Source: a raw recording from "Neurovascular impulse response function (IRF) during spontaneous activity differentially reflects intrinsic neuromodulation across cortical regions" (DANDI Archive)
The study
The authors use widefield imaging of the dorsal cortex in awake, head-fixed mice to ask how spontaneous neuronal activity, haemoglobin changes and release of norepinephrine or acetylcholine relate. Pupil, whisking and body movement track arousal.

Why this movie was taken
It is one of many resting-state recordings, not chosen for what it shows, and may be uneventful. Female Thy1-jRGECO1a mouse with EEG electrodes, windows over both hemispheres, anterior up; no stimulus or drug is listed. Left: population neuronal calcium (jRGECO1a). Middle: norepinephrine (GRAB-NE). Right: total haemoglobin (blood volume, from reflectance; dilating vessels brighten). All show the same field as change from each pixel's clip median; brighter is more. Black to white: calcium -5.8 to +8.4% dF/F, GRAB -3.0 to +3.3% dF/F, haemoglobin -2.0 to +2.0 uM. The excerpt lasts 54 s (181 frames, about 0.3 s apart); in the middle and right panels every other frame is interpolated. Single cells are not resolved. Fluorescence was corrected for haemoglobin absorption, but vessel artefacts can remain; motion and bleaching were not corrected. Mean pupil diameter was 30-33% of eye diameter until about 18 s and 25-28% after 20 s (recording median 32). Spatial scale not recorded.

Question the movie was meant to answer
How do calcium, norepinephrine signal and blood volume vary over space and time at rest, and does the relation between calcium and blood volume depend on neuromodulation?

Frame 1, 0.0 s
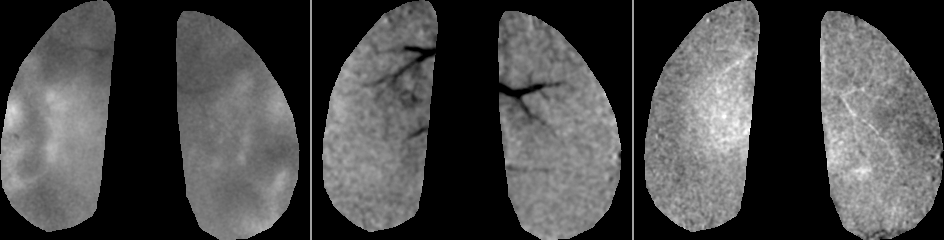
The dorsal cortex of this awake mouse couples three systems. Thy1-expressing excitatory neurons carry jRGECO1a, so the calcium signal reports summed population activity, including neuropil. Locus coeruleus axons release norepinephrine across the cortex, and GRAB-NE senses it outside cells. Arterioles set blood volume: local activity usually dilates them within a second or two, whereas norepinephrine, from other work, tends to constrict them and follows arousal. The recording asks how these signals relate at rest, and whether neuromodulatory state changes how calcium maps onto blood volume.

The cortex is currently active in patches. Calcium is raised in lateral and central-posterior territory of the left hemisphere, probably somatosensory and neighbouring areas, with weaker patches in the right, while frontal cortex is lower on both sides. Norepinephrine is close to its clip median and nearly uniform across tissue; the sharp dark branches near the midline follow vessels and are probably residual haemoglobin artefact rather than local loss of transmitter. Blood volume is raised in medial left cortex, and thin branching vessels stand out in both hemispheres, consistent with dilated arterioles. That medial focus only partly overlaps the calcium patches, but one frame cannot separate delayed coupling from independent vascular tone. The pupil is in its wider phase, suggesting relatively higher arousal than later.

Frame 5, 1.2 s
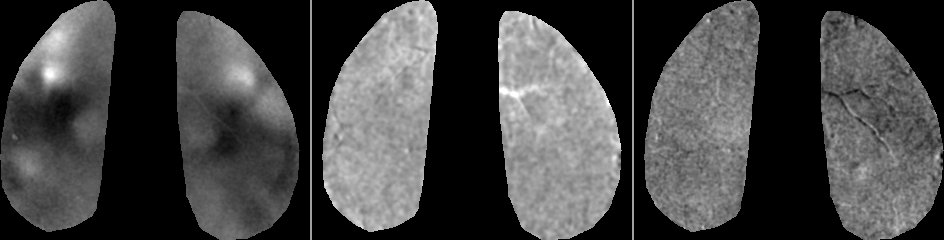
Cortical excitatory populations are switching active territory within a few hundred milliseconds. Left lateral cortex, probably somatosensory, flares at 0.9 s without an equally strong right partner. By 1.2 s calcium there has collapsed, and compact foci have risen in frontolateral, probably motor, cortex of both hemispheres beside quiet central territory. This near-mirror pattern suggests callosal or shared thalamic drive, with the quiet zones perhaps reflecting withdrawn excitation or inhibition.

Norepinephrine rises almost uniformly in both hemispheres between 0.6 and 1.2 s, as expected if locus coeruleus axons release it broadly. Blood volume falls, and the left medial focus fades. Because much of that fall precedes the norepinephrine rise, this release cannot have started it; decay of earlier dilation is likelier, with constriction possibly adding later. The right midline vessel reverses oppositely in GRAB-NE and haemoglobin, supporting residual absorption artefact, though its paired edges in haemoglobin also suggest slight movement. The new calcium foci have no matching blood-volume rise yet, which fits vascular delay.

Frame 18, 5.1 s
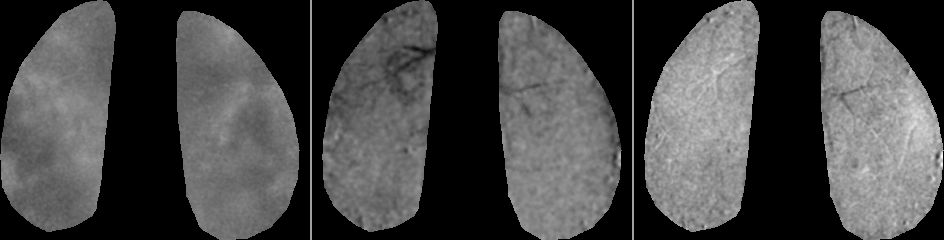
Excitatory populations keep passing activity between regions in sub-second episodes. Left lateral cortex, probably somatosensory, fires alone at 1.5 s while right lateral cortex is low, and a mostly left central patch follows at 1.8 s. Lateral cortex then fires on both sides in quick succession, left at 3.3 s and right at 3.6 s, after frontolateral cortex had fallen far below its median. Medial posterior territory leads at 3.9 s, frontolateral foci return at 4.5 s, and by 5.1 s calcium is nearly even. The near-mirror patterns support shared callosal or thalamic drive, though the 1.5 s burst shows one hemisphere can act alone.

Blood volume over right lateral cortex stands about 0.5 uM above the rest by 4.2-4.8 s, roughly a second after its burst, as delayed dilation would predict. The left focus, similar in strength, gains only about 0.2 uM, so coupling is uneven. Nor did the 1.2 s frontolateral foci gain a clear partner, weakening my vascular-delay suggestion.

GRAB-NE fluctuates, ending lower as blood volume rises broadly and branches stand out. Less constriction is possible, but left anterior vessels reverse between the two signals, so residual absorption may contribute.

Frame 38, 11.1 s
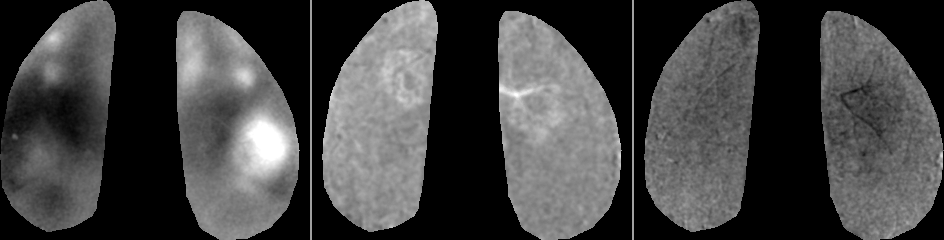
Blood vessels now follow a neuronal episode with a clear delay. Excitatory populations across frontal and anterolateral cortex of both hemispheres activate together at 6.0 s and more strongly at 6.6 s, with a bilateral lateral burst between, while central cortex stays low. By 7.2 s frontolateral calcium has dropped below its median, yet blood volume there stands 0.6-0.8 uM above the rest and is low centrally, echoing the earlier calcium map. This is the strongest evidence so far for neurovascular dilation lagging by about a second. The left lateral focus at 9.0 s gains no comparable rise by 11.1 s, but it is weak, so this says little about coupling.

GRAB-NE darkens frontally at 7.2-8.1 s as blood volume rises there; local norepinephrine loss is possible, but residual absorption is likelier. By 10.8 s GRAB-NE is broadly higher, with medial rings, while blood volume is low. Blood volume was already falling at 10.2 s, so constriction by norepinephrine is unlikely to have started it.

Right lateral cortex, probably somatosensory, now fires strongly without an equal left partner, while smaller frontolateral foci are bilateral. Its vascular response, if any, is still to come.

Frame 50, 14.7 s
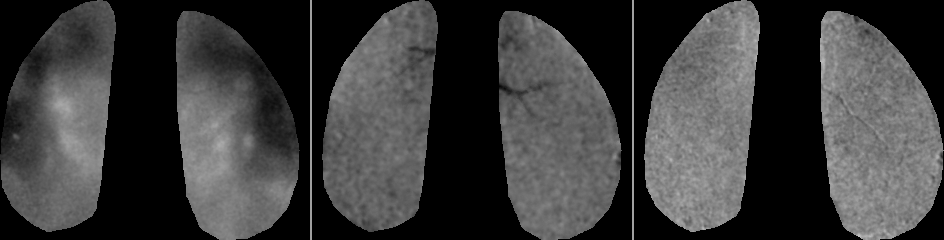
Excitatory populations alternate between lateral bursts and a cortex-wide lull. Left lateral cortex joins the right burst within 0.3 s, at 11.4 s, and both sides are quiet by 12.0 s. At 12.0-12.9 s calcium is low almost everywhere, most deeply in frontolateral cortex and, by the end, where the right focus had fired, suggesting shared withdrawal of excitation or post-burst inhibition. Vessel traces in calcium at 12.3 s mean residual absorption may add to the dip. Lateral cortex fires again, left at 13.2 s and right at 13.5 s, then falls as medial-central territory becomes modestly active by 14.7 s.

Blood volume drops across both hemispheres to about -0.8 uM at 11.4 s, the deepest trough so far, and mostly recovers by 12.0 s; no matching broad calcium change precedes it, so a shared vascular or pressure change is likelier than local coupling. Against this swing, right lateral cortex stands about 0.3 uM above the rest at 12.0-12.6 s, roughly a second after its burst: the awaited vascular response. Lateral cortex on both sides again stands about 0.3 uM higher at 13.8 s. By 14.7 s blood volume is even and back at its median. GRAB-NE stays raised until 13.8 s and falls only by 14.4 s, so weaker noradrenergic constriction did not start that recovery.

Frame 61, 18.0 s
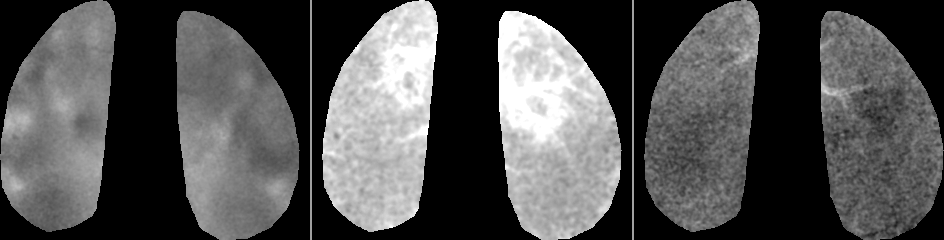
A large, fast GRAB-NE signal now covers the whole dorsal cortex, but its origin is uncertain. It is slightly low at 17.4 s, then by 18.0 s is about 2% above its median in both hemispheres, saturating in medial frontal cortex. Broad release by locus coeruleus axons could do this. In other mice, however, those axons fire with whisking and pupil dilation (PMC10238096), whereas here whisking and body movement stay level and the pupil narrows. A mutant sensor designed not to respond to norepinephrine, recorded in another mouse of this study, also swings by nearly 2% within 0.6 s, so a non-noradrenergic source remains possible. The frontal rings fill the same patches as at 10.8-12.0 s, so they probably reflect uneven sensor expression or tissue optics rather than a new site of release.

Blood volume is already falling by 17.4 s, so this surge did not start the decline; constriction could deepen it at 18.0 s. Blood volume is lowest behind the brightest GRAB-NE territory, so simple absorption does not explain the whole pattern.

Excitatory populations show no matching surge. Calcium foci move from central to frontolateral cortex by 16.2 s and back to central at 16.5-16.8 s; lateral cortex fires on both sides at 17.7 s, stronger on the left, and only modest foci remain by 18.0 s.

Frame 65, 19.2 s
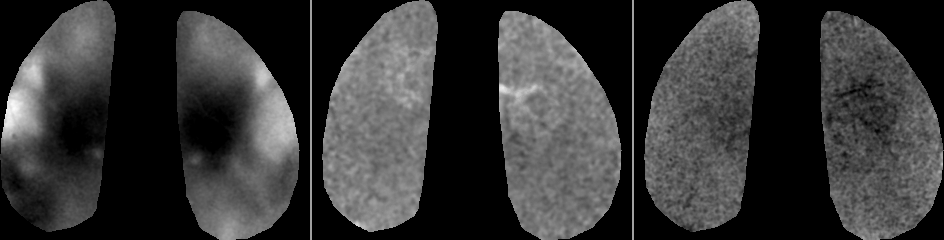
Excitatory populations in lateral cortex of both hemispheres, probably somatosensory, fire together by 19.2 s while medial-central cortex drops far below its median. The switch is abrupt: at 18.9 s anterolateral cortex was itself deeply low and only the left lateral focus had begun to rise. The mirror symmetry suggests shared thalamic or callosal drive, with inhibition or withdrawn excitation medially. Both calcium domains are broad and do not trace vessels, so they are probably neuronal.

GRAB-NE declines from its 18.0 s surge over about a second: it is still near +0.9% at 18.6 s and reaches its median at 19.2 s, with faint medial frontal rings left. Paired bright-dark edges along vessels appear at 18.6 s, after the peak, so the brain shifted slightly then; the same edges are not seen at 18.0 s, so movement alone does not account for the surge. Whether norepinephrine contributed stays open.

Blood volume stays low, especially in right medial cortex, where it fell before calcium did, so that trough cannot have caused it. The dark branches may be partly displaced rather than constricted vessels. No lateral vascular response is clear yet.

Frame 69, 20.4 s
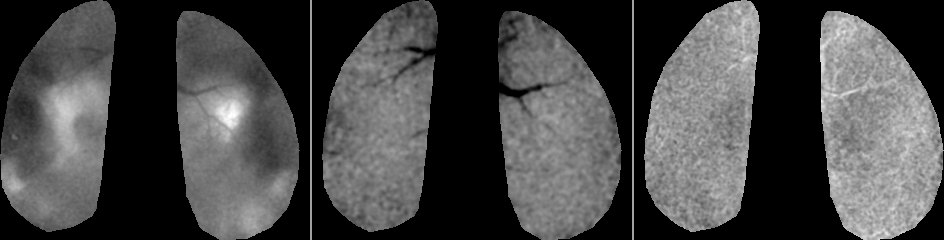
Excitatory populations have handed activity from lateral to central cortex on both sides. The lateral bursts persist at 19.5 s and collapse by 19.8 s, when anterolateral cortex is deeply low. By 20.4 s a broad left central patch and a more compact right one occupy territory that was strongly suppressed at 19.2 s. Shared callosal or thalamic drive, perhaps with rebound from suppression, could explain this bilateral reversal.

Blood volume switches from low to high between 19.8 and 20.4 s, about a second after the lateral bursts. Dilation after those bursts could contribute, but the rise is widespread, so a shared vascular oscillation is also likely. Medial cortex lags, and its new calcium foci appear too late to have started the rise.

GRAB-NE falls slightly, mainly frontally, as vessel branches go from bright to dark and brighten in haemoglobin. That opposition favours residual absorption over norepinephrine loss. It also suggests the dark branches at 19.2 s were at least partly real low blood volume, not just displacement.

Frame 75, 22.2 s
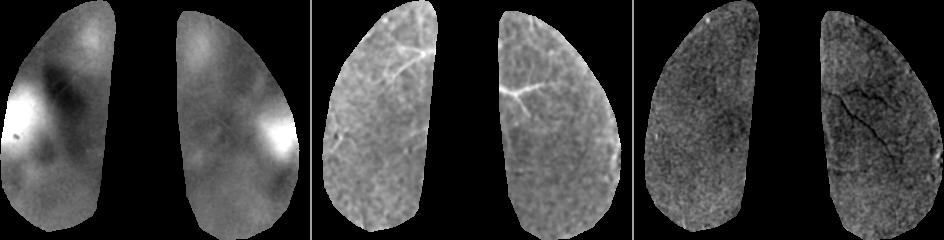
Excitatory populations in lateral cortex, probably somatosensory, have fired abruptly and strongly enough to saturate the calcium range on both sides. The central patches fade by 21.0 s and calcium is nearly even at 21.3 s. At 21.6 s the sides differ, with a small left anterolateral focus and a broader right lateral one. The near-mirror burst appears only by 22.2 s, so shared thalamic or callosal drive seems to synchronise the hemispheres late. A deeply low strip beside the left burst may reflect lateral inhibition or withdrawn excitation.

Blood volume has been sinking since 20.4 s, slowly at first and then steeply to about -0.8 uM by 22.2 s. GRAB-NE was itself still falling until 21.0 s and is only modestly raised at 22.2 s, more in frontal cortex. Noradrenergic constriction therefore did not start this decline and could only have deepened it. GRAB-NE vessels turn bright as some right haemoglobin branches darken, so residual absorption contributes, although the branches match only partly. Any dilation after the new lateral bursts is not yet visible.

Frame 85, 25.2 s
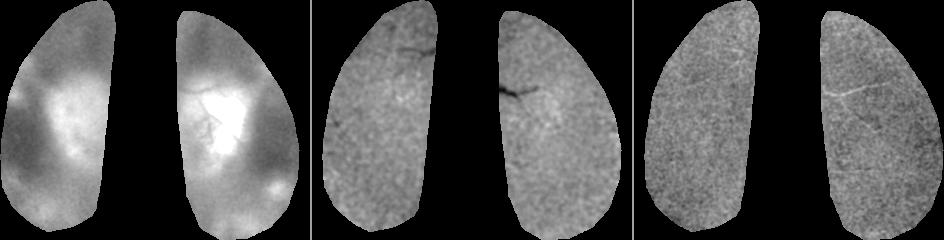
Excitatory populations move from lateral to central activity twice, as at 19-20 s. The 22.2 s lateral bursts collapse into deep suppression by 22.8 s as central-posterior cortex rises modestly. Calcium is low over much of cortex at 23.7 s; lateral cortex then fires on the left at 24.0 s and on the right at 24.3 s. By 25.2 s strong central patches appear on both sides, averaging 6-7%, flanked by low lateral cortex. Rebound, intracortical relay or separate thalamic drives could each give this order; the narrower pupil would fit lower arousal.

Blood volume over lateral cortex of both hemispheres stands about 0.4 uM above the rest at 22.8 s, 0.6 s after the bursts, while medial-central cortex stays low: local dilation on top of a low shared level. Blood volume then becomes uniformly high by 23.4 s, which probably reflects a shared vascular change.

GRAB-NE is still high as that rise begins and low when blood volume falls by 24.3-24.6 s, so norepinephrine changes probably started neither. Opposite vessel contrast at 25.2 s again indicates residual absorption. Any vascular response to the new central bursts is not yet clear.

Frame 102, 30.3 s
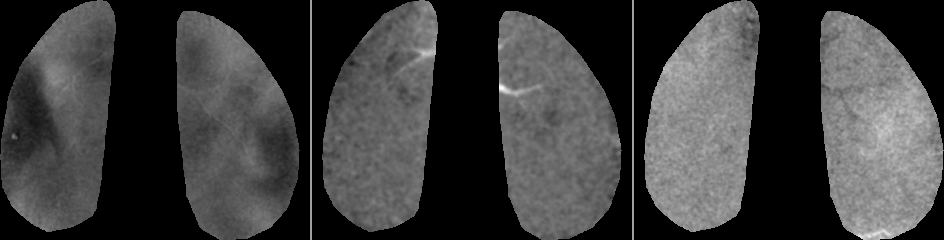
Arterioles in central cortex now respond locally to the central bursts. Excitatory populations there quiet by 26.1 s, when blood volume is rising over the same patches, then fire again on both sides at 26.4 s. Right central blood volume stands about 0.4 uM above the rest at 26.4-27.0 s, with fine branches standing out, and the left about 0.2 uM, though calcium was only slightly stronger on the right. GRAB-NE darkens over those patches at 27.0 s, so residual absorption is likelier than local norepinephrine loss.

Lateral cortex fires modestly on both sides at 27.6 s without a local vascular response. Frontolateral cortex fires more strongly at 28.2 s, and blood volume there stands 0.2-0.3 uM above the rest at 28.8-29.4 s. Central activity follows at 29.4 s, weaker and mostly right, and lateral cortex is deeply low by 30.3 s.

GRAB-NE swings by about 2% between 28.8 and 29.4 s while mean blood volume stays at its median, so neither constriction nor absorption by total haemoglobin explains that swing; its vessels flip from dark to bright, which still points to an optical component. The broad blood-volume rise at 30.0 s, strongest in right lateral-central cortex, may combine a shared vascular change with local dilation.

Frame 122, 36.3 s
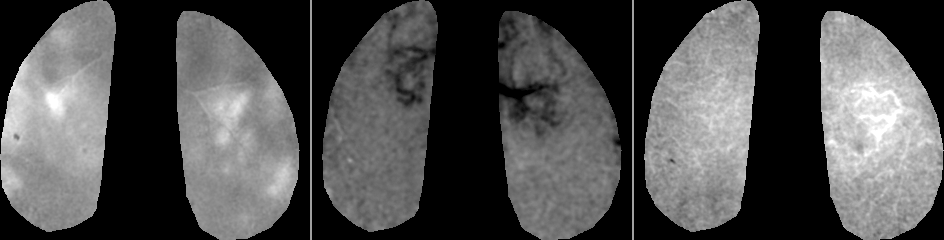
Right central arterioles now give another strong local response, with a branching network saturating by 36.0-36.3 s over territory where calcium peaked at 35.1 s. Right central blood volume stands 0.5 uM above the rest by 35.4 s and 0.7 by 36.0 s. Neuronal dilation probably sharpened this pattern, but blood volume was already broadly raised at 34.8 s, before the burst, so a shared vascular drive likely contributes. Left central calcium, which also rose at 35.1 s but less, gains a smaller local rise.

Earlier responses were weaker. Lateral cortex, probably somatosensory, fires on both sides at 30.6-30.9 s; the left stays high until 31.5 s while the right drops. Lateral blood volume stands only about 0.3 uM above the rest, left at 31.2 s and right at 31.8 s, before a broad rise at 32.4 s. Blood volume then falls, with a right central trough at 34.2 s. Calcium fragments into small, often unpaired foci before the 35.1 s central burst, and is broadly raised by 36.3 s.

GRAB-NE drops broadly at 35.4 s as blood volume jumps, and by 36.3 s has partly recovered in tissue while medial-frontal vessels and the surrounding patches stay dark. Residual absorption probably explains the vessels; whether norepinephrine changes is not clear.

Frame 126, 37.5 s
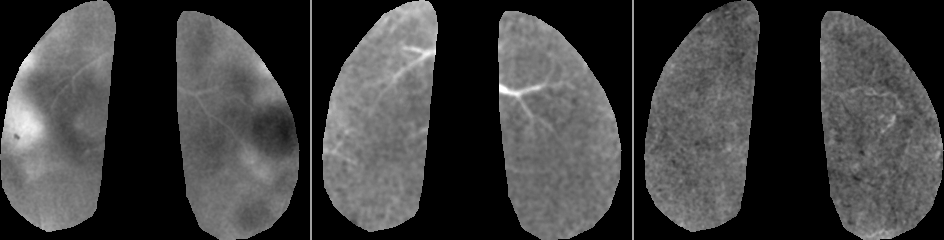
Right central blood volume peaks at 36.6 s, when the filled network extends to its medial trunk, then falls quickly. Blood volume in both hemispheres is near its median by 37.2 s and below it by 37.5 s, while a few arteriolar segments stay raised, so the local dilation outlasts the wider rise. The left hemisphere falls too, though its central calcium response gained no such network, suggesting a shared vascular change with focal dilation added on the right.

Excitatory populations hand activity outward as central calcium fades by 36.9 s. At 37.2 s anterolateral foci flank deeply low lateral cortex on both sides; by 37.5 s the left lateral zone, probably somatosensory, fires strongly while the right stays suppressed. Rebound could explain the left burst, but not the asymmetry alone.

GRAB-NE tissue signal rises modestly only at 37.5 s, after blood volume began falling, so noradrenergic constriction did not start that fall. Medial vessels flip from dark to bright, again implicating absorption.

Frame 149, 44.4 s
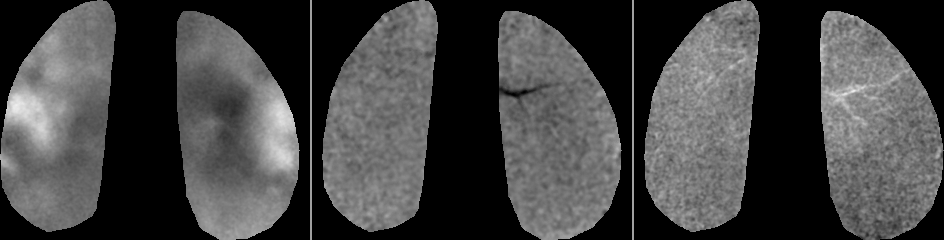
Excitatory activity rises across nearly the whole dorsal cortex at 37.8 s, the broadest calcium event so far, just as blood volume reaches its deepest trough, about -1.0 uM in both hemispheres. The trough began before this event and reverses by 38.4 s, so local coupling does not explain it; a shared vascular or pressure change is likelier. Bright vessel traces in calcium mean residual absorption may add to the apparent activity.

Right central cortex then shows sustained local coupling. Its neurons stay active at 38.1-39.0 s, and blood volume over them stands 0.6-0.7 uM above the rest at 39.0-39.6 s, against about 0.2 uM or less on the left. They fire again, with the medial-central zone, at 40.2-40.8 s, and the patch stays about 0.4 uM above the rest through 42.0 s. A right lateral burst at 39.6 s, without a left partner, gains no clear lateral response. Anterolateral neurons of both hemispheres activate at 42.0 s, and blood volume there stands about 0.3 uM higher at 42.6 s. The 43.2 s rise spans nearly all cortex, too broad for this activity alone. By 44.4 s lateral cortex fires on both sides.

GRAB-NE dips at 40.8 and 43.2 s as blood volume rises. Less noradrenergic constriction is possible, but the right trunk's opposite contrast still favours residual absorption.

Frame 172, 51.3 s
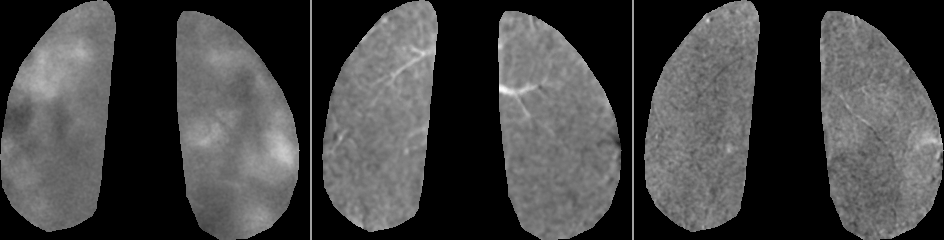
Right central cortex again shows local neurovascular coupling. The lateral bursts, which peak at 44.7 s, give way by 45.6 s to deep suppression across anterolateral cortex. Right central neurons then fire at 46.2 and 46.8 s, averaging about 6%, with a weaker left partner. Right central blood volume stands about 0.5 uM above the rest from 46.8 to 48.0 s, by when the left side has fallen. Local dilation probably outlasts any shared change there, although paired bright-dark edges suggest slight movement.

The lateral bursts gain a partial response: at 45.6 s blood volume is higher laterally than centrally on both sides. Lateral cortex fires bilaterally again at 50.1 s and more strongly at 50.7 s, when calcium rises over most of the cortex by about 3.5%. By 51.3 s blood volume shows no broad rise; only right lateral cortex is modestly raised, including a vessel segment already bright at 46.8 s. Cortex-wide activity therefore need not produce a cortex-wide vascular rise.

GRAB-NE falls to its low at 47.4 s and rises until 48.6 s, while blood volume is already falling from 46.8 s. Noradrenergic constriction could deepen that fall but did not start it, and vessels flipping from dark to bright again implicate absorption.

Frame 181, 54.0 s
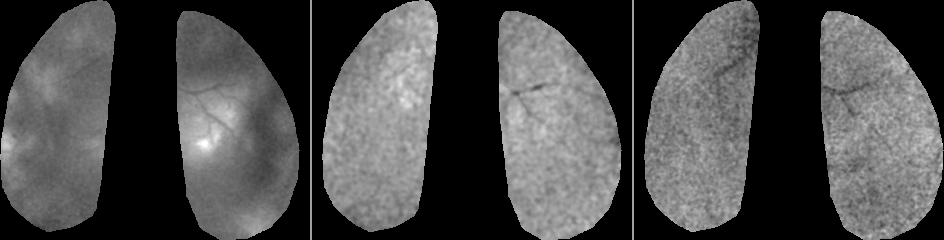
Excitatory populations end the clip with another change from lateral to central activity. Lateral neurons, probably somatosensory, fire modestly on both sides at 52.8-53.1 s beside low central cortex. Right central activity emerges at 53.4 s and is clear by 54.0 s, with little left partner and low right lateral cortex. This order is not a rule: over the whole clip, central activity in the two seconds after lateral bursts was no higher than at other times, so a relay from lateral to central cortex is not supported. Lateral cortex itself did regularly fall below its usual level about a second after its bursts.

Blood volume falls from 52.2 to 53.4 s, then returns to its median by 54.0 s. Through this swing right lateral cortex stays 0.3-0.4 uM above the rest, which fits local dilation, but the breadth of the swing points to a shared vascular change; any response to the final central burst lies beyond the clip.

GRAB-NE peaks broadly at 53.4 s, after that fall began, so constriction could only deepen it. The medial-frontal rings occupy the same patches as at 18.0 s, and those patches were dark at 35.4-36.6 s. A fixed feature such as uneven sensor expression explains this better than local release. At 54.0 s the right medial trunk is dark in all three signals, which simple opposite-sign absorption cannot explain.

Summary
Excitatory neurons and blood vessels interact locally across this resting cortex, on top of broad swings that neurons do not explain. Neuronal populations pass activity between regions within a few hundred milliseconds, often in near-mirror patterns that suggest shared thalamic or callosal drive. Lateral cortex, probably somatosensory, fires in brief bursts and falls below its usual level about a second later. Some bursts are followed by central activity (19.2-20.4, 22.2-25.2, 44.4-46.8, 52.8-54.0 s), but no more often than chance.

Blood volume has two parts. A broad part rises and falls in both hemispheres over about 2-5 s and does not follow mean calcium. Once it is removed, local blood volume follows local calcium by 0.6-1.2 s (mean correlation about 0.4; at most 0.11 when the two are shifted in time), in every region. Clear cases are frontolateral cortex at 7.2 s, lateral cortex at 4.2-4.8, 12.0 and 22.8 s, and central cortex at 26.4-27.0, 35.4-36.6, 39.0 and 46.8-48.0 s.

GRAB-NE varies broadly, often opposite to blood volume. Its source is uncertain: a mutant sensor designed not to respond to norepinephrine, recorded in another mouse of this study, fluctuates as much (SD 0.7%, here 0.6%) and in that clip tracked the pupil.

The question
The movie answers the question partly. Calcium is regional and fast (22.2 s), while GRAB-NE and blood volume are mostly widespread, with local blood-volume patches added (27.0, 36.3 s). Local coupling is consistent in timing but uneven in size: the change per unit calcium is largest in right central cortex, about 0.15 uM per %, against 0.09 in left central and 0.05-0.07 in lateral cortex.

It gives no sign that neuromodulation changes that relation. Local coupling is similar before 18 s and after 20 s, when the pupil is narrower (about 0.10 and 0.09 uM per %; the difference is within sampling error), though one transition has little power. Blood volume often began falling before GRAB-NE rose (17.4-18.0, 20.4-21.6, 37.2-37.5, 52.2-53.4 s), which argues against norepinephrine starting those falls. GRAB-NE is slightly lower after the pupil narrows, but bleaching and non-noradrenergic signal are not excluded. Acetylcholine was not measured.

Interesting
1. Lateral cortex regularly falls silent about a second after its bursts, yet central cortex does not follow; if anything central activity precedes lateral by about 1.2 s (correlation about 0.3). Recurrent inhibition or withdrawn thalamic drive could cause the silence. I am fairly sure of the silence, less of the central lead, which was less clear in another recording of this mouse. EEG and layer recordings with thalamic silencing could test it.

2. Right central cortex gives a larger vascular response per unit calcium than left. At 36.3 s both sides have calcium foci, yet only the right fills a branching network. Vascular supply, reactivity or window quality may differ. I am fairly sure of the asymmetry here; equal optogenetic drive on both sides, with two-photon vessel diameters, across mice, could test it.

3. Blood volume swings in both hemispheres without being driven by mean calcium: troughs at 11.4, 22.2 and 37.8 s, and no broad rise after cortex-wide calcium at 50.7 s. Much of this is at or above the upper end of the vasomotion band, 0.05-0.25 Hz in awake mice (PMC12361817). Pressure, breathing or heartbeat could contribute, because sampling every 0.6 s can fold fast rhythms into slow ones. I am sure of the breadth, unsure of the cause. Full-rate data with blood pressure and respiration could separate these.

